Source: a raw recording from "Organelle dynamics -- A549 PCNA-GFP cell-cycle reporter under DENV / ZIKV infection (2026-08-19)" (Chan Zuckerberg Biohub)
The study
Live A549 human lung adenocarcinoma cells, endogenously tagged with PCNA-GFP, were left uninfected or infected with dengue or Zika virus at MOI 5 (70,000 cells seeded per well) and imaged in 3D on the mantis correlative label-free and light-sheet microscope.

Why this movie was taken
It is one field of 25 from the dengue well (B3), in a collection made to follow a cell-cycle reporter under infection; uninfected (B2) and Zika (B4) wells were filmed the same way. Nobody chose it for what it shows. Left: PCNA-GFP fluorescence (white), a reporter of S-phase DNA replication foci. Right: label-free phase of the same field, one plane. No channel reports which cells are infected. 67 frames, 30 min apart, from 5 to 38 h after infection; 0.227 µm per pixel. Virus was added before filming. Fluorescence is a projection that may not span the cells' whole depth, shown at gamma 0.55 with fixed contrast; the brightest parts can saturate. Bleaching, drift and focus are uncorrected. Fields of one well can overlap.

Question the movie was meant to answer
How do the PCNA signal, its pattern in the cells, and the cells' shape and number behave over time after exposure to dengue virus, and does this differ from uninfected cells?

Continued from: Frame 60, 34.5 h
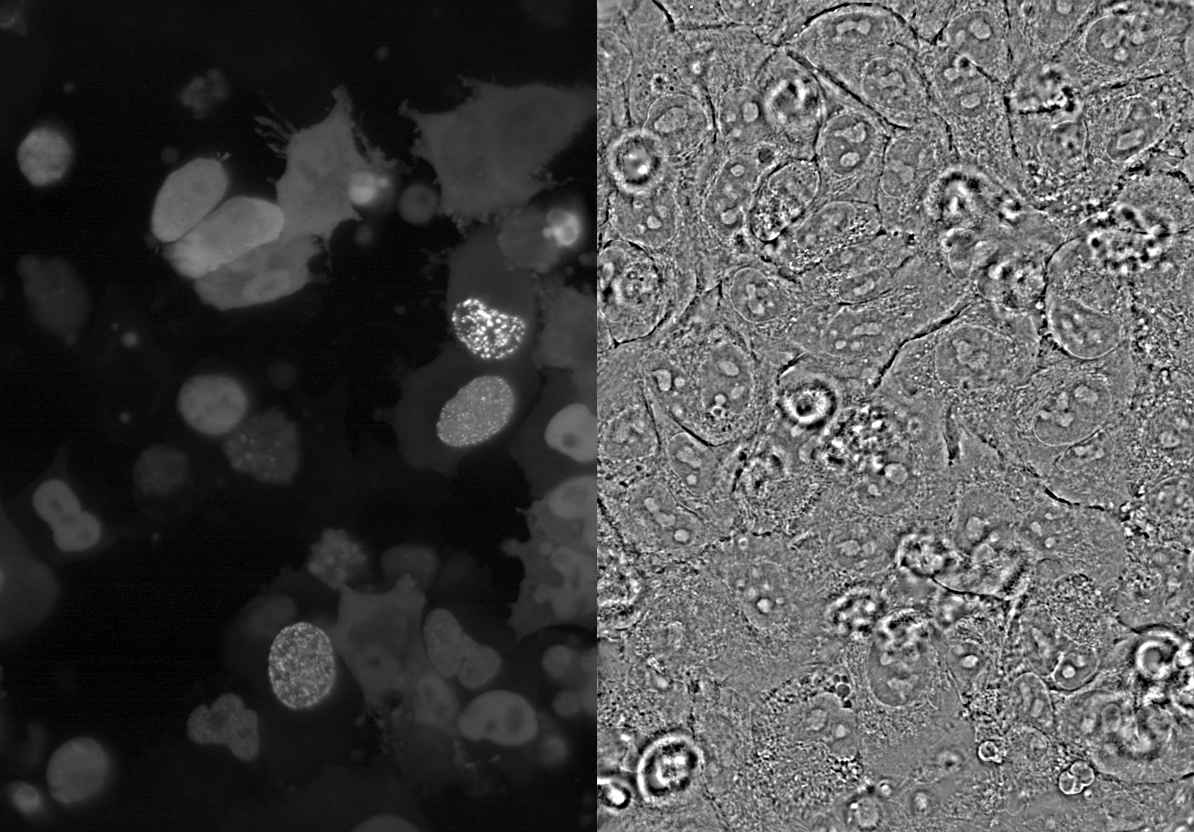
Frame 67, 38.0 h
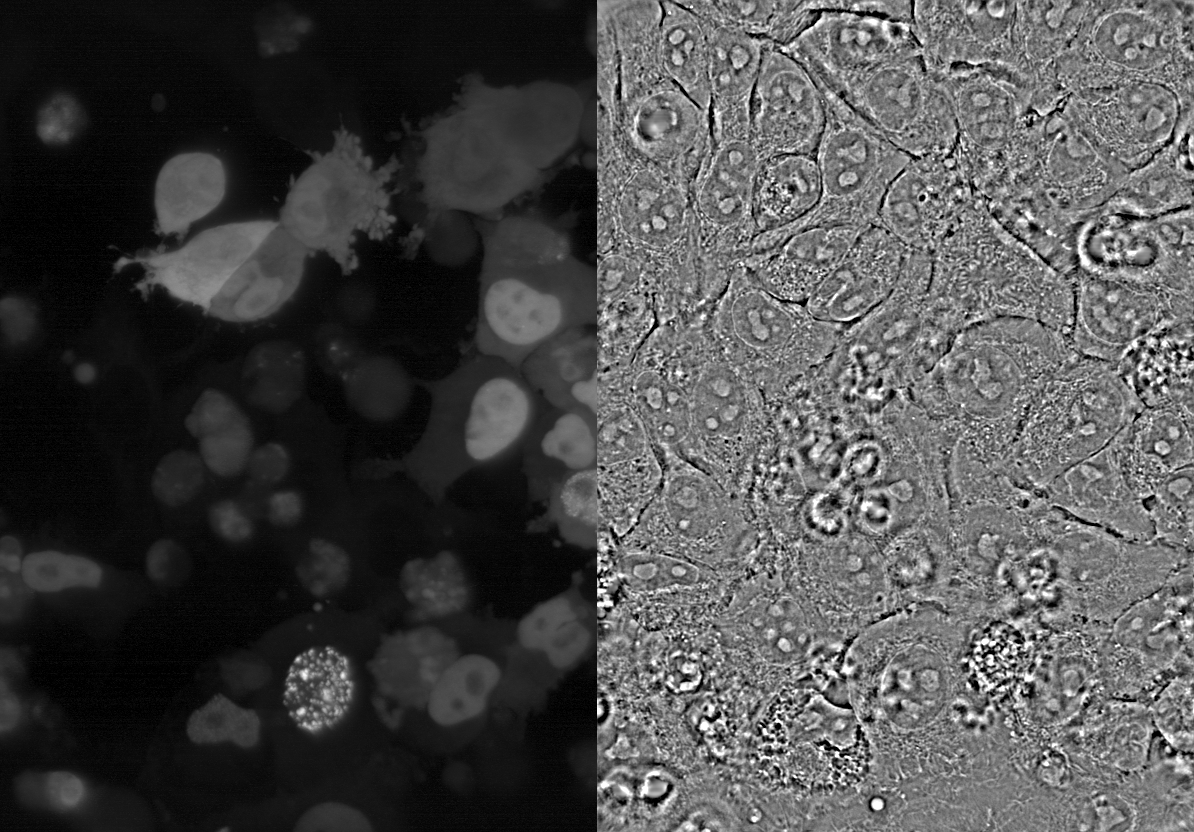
The paired sister nuclei both finish S phase. The upper one's large clusters persist at 35.0 h, shrink to a few spots at 35.5 h, and give way to smooth PCNA by 36.0 h. The lower nucleus loses its last small foci by 37.5 h, so its replication was slow rather than stalled. Having entered S at 17.0 and 18.5 h, each took about 19 h. Both are probably in G2 at the end. The nucleus below centre, in S phase since 25.5 h, builds larger clusters, as expected on approach to late S.

Near the top, PCNA still fills whole cell bodies although phase shows nuclei with nucleoli. Faulty import or retention fits that better than an unfinished mitosis. The spread cell beside the below-centre nucleus probably dies, giving way to a speckled, granular body, while vesicles fill the cytoplasm around the lobed nucleus.

No PCNA-visible cell divides, but at the lower right a cell lacking detectable reporter rounds at 37.0 h and is two rounded cells by 37.5 h, so mitosis has not stopped in the layer. Overall, brisk early replication and division gave way to slower S phases, deaths from about 20 h and PCNA mislocalization after mitosis. Linking these to dengue requires comparison with uninfected fields.

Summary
A549 cells copy their DNA once per cycle, and PCNA, the polymerase clamp, shows it: diffuse outside S phase, focal during replication, then clustered at late-replicating chromatin. At 5 h about half of the PCNA-visible nuclei held foci. Through about 20 h cells entered S, cleared late clusters (often within 30 min), and mostly reached mitosis 1.5 to 3 h later, with two slow cells taking about 5 h. PCNA spread through the cell at mitosis and usually refilled daughter nuclei within an hour, although one cell that divided at 9 h took about 4 h. Both daughters of a 10 h division re-entered S after 3 to 4 h. One cell completed S in about 11.5 h, but two sisters that entered S at 17 and 18.5 h each took about 19 h.

The first clear death came at 14 to 15 h, in a cell with S-phase foci. Deaths multiplied from about 20 h and clustered near 25 to 27 h and 31 h, with shrinkage, blebbing and granular remains suggesting apoptosis; they struck S-phase cells, G2 cells and daughters that had never begun to replicate. From the mitoses at 19 to 20 h onward, surviving cells repeatedly failed to concentrate PCNA in their nuclei. The last clear division of a PCNA-visible cell was at 29 h, but cells without detectable reporter divided at about 31 and 37 h. The sisters finished S by 36 and 37.5 h, and another nucleus held late-S clusters at 38 h.

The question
The movie answers most of the descriptive part. A rough automatic count of isolated PCNA-visible nuclei fell from 16 (10 focal) at 5 h to 10 (1 focal) at 38 h; overlap, bleaching and focus limit it. Granular or refractile texture covered about 0.2% of the phase field at 5 h and about 5% near 25 h. Dying bodies can also look speckled, so foci there do not prove replication. Phase still shows an extensive layer at 38 h.

Compared with uninfected cells, the clearest difference is death: the same texture measure rose to about 4.7% in another dengue-well field but stayed at or below 1.5% in three uninfected fields. Those fields are sparser and come from one well, so crowding is not excluded. Other changes are less specific. Uninfected cells also include S phases longer than 15 h, a nucleus that stayed smooth for about 18 h, and a few cells that kept PCNA dispersed after mitosis, although several late uninfected mitoses refilled their nuclei within 1 to 2.5 h. Slow replication here could therefore reflect illumination or culture as much as dengue. No channel shows which cells were infected.

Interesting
Several interphase-looking cells hold PCNA throughout the cell although phase shows nuclei. Most followed a mitosis from 19 h on, but one lost nuclear contrast near 33 h without rounding. Nuclear import or envelope integrity may have failed, or mitotic exit gone wrong. Dengue reduces several nucleoporins in Huh7 cells by 24 h [PMC7354628], but uninfected fields show occasional similar cells. The mislocalization is fairly certain, its excess under dengue only suggestive. An NLS reporter with nucleoporin, lamin and dengue NS3 staining would separate these.

Some nuclei lost fine foci without visible late clusters, and two regained a pattern for an hour or less, at 23 to 25.5 h, before dying by 26 h. Replication stress could precede death, though 30-min sampling may miss late S. I hold this tentatively. EdU pulses, γH2AX and a live caspase reporter, imaged faster, would test it.

Many nuclei without detectable PCNA-GFP look intact in phase at 38 h, and some still divided, while many PCNA-visible cells died. Reporter cells might be more vulnerable to light or virus, but their deaths are also easier to see, so confidence is low. Blinded phase-only death scoring in infected and uninfected wells, with and without illumination, plus viral staining, would test this.

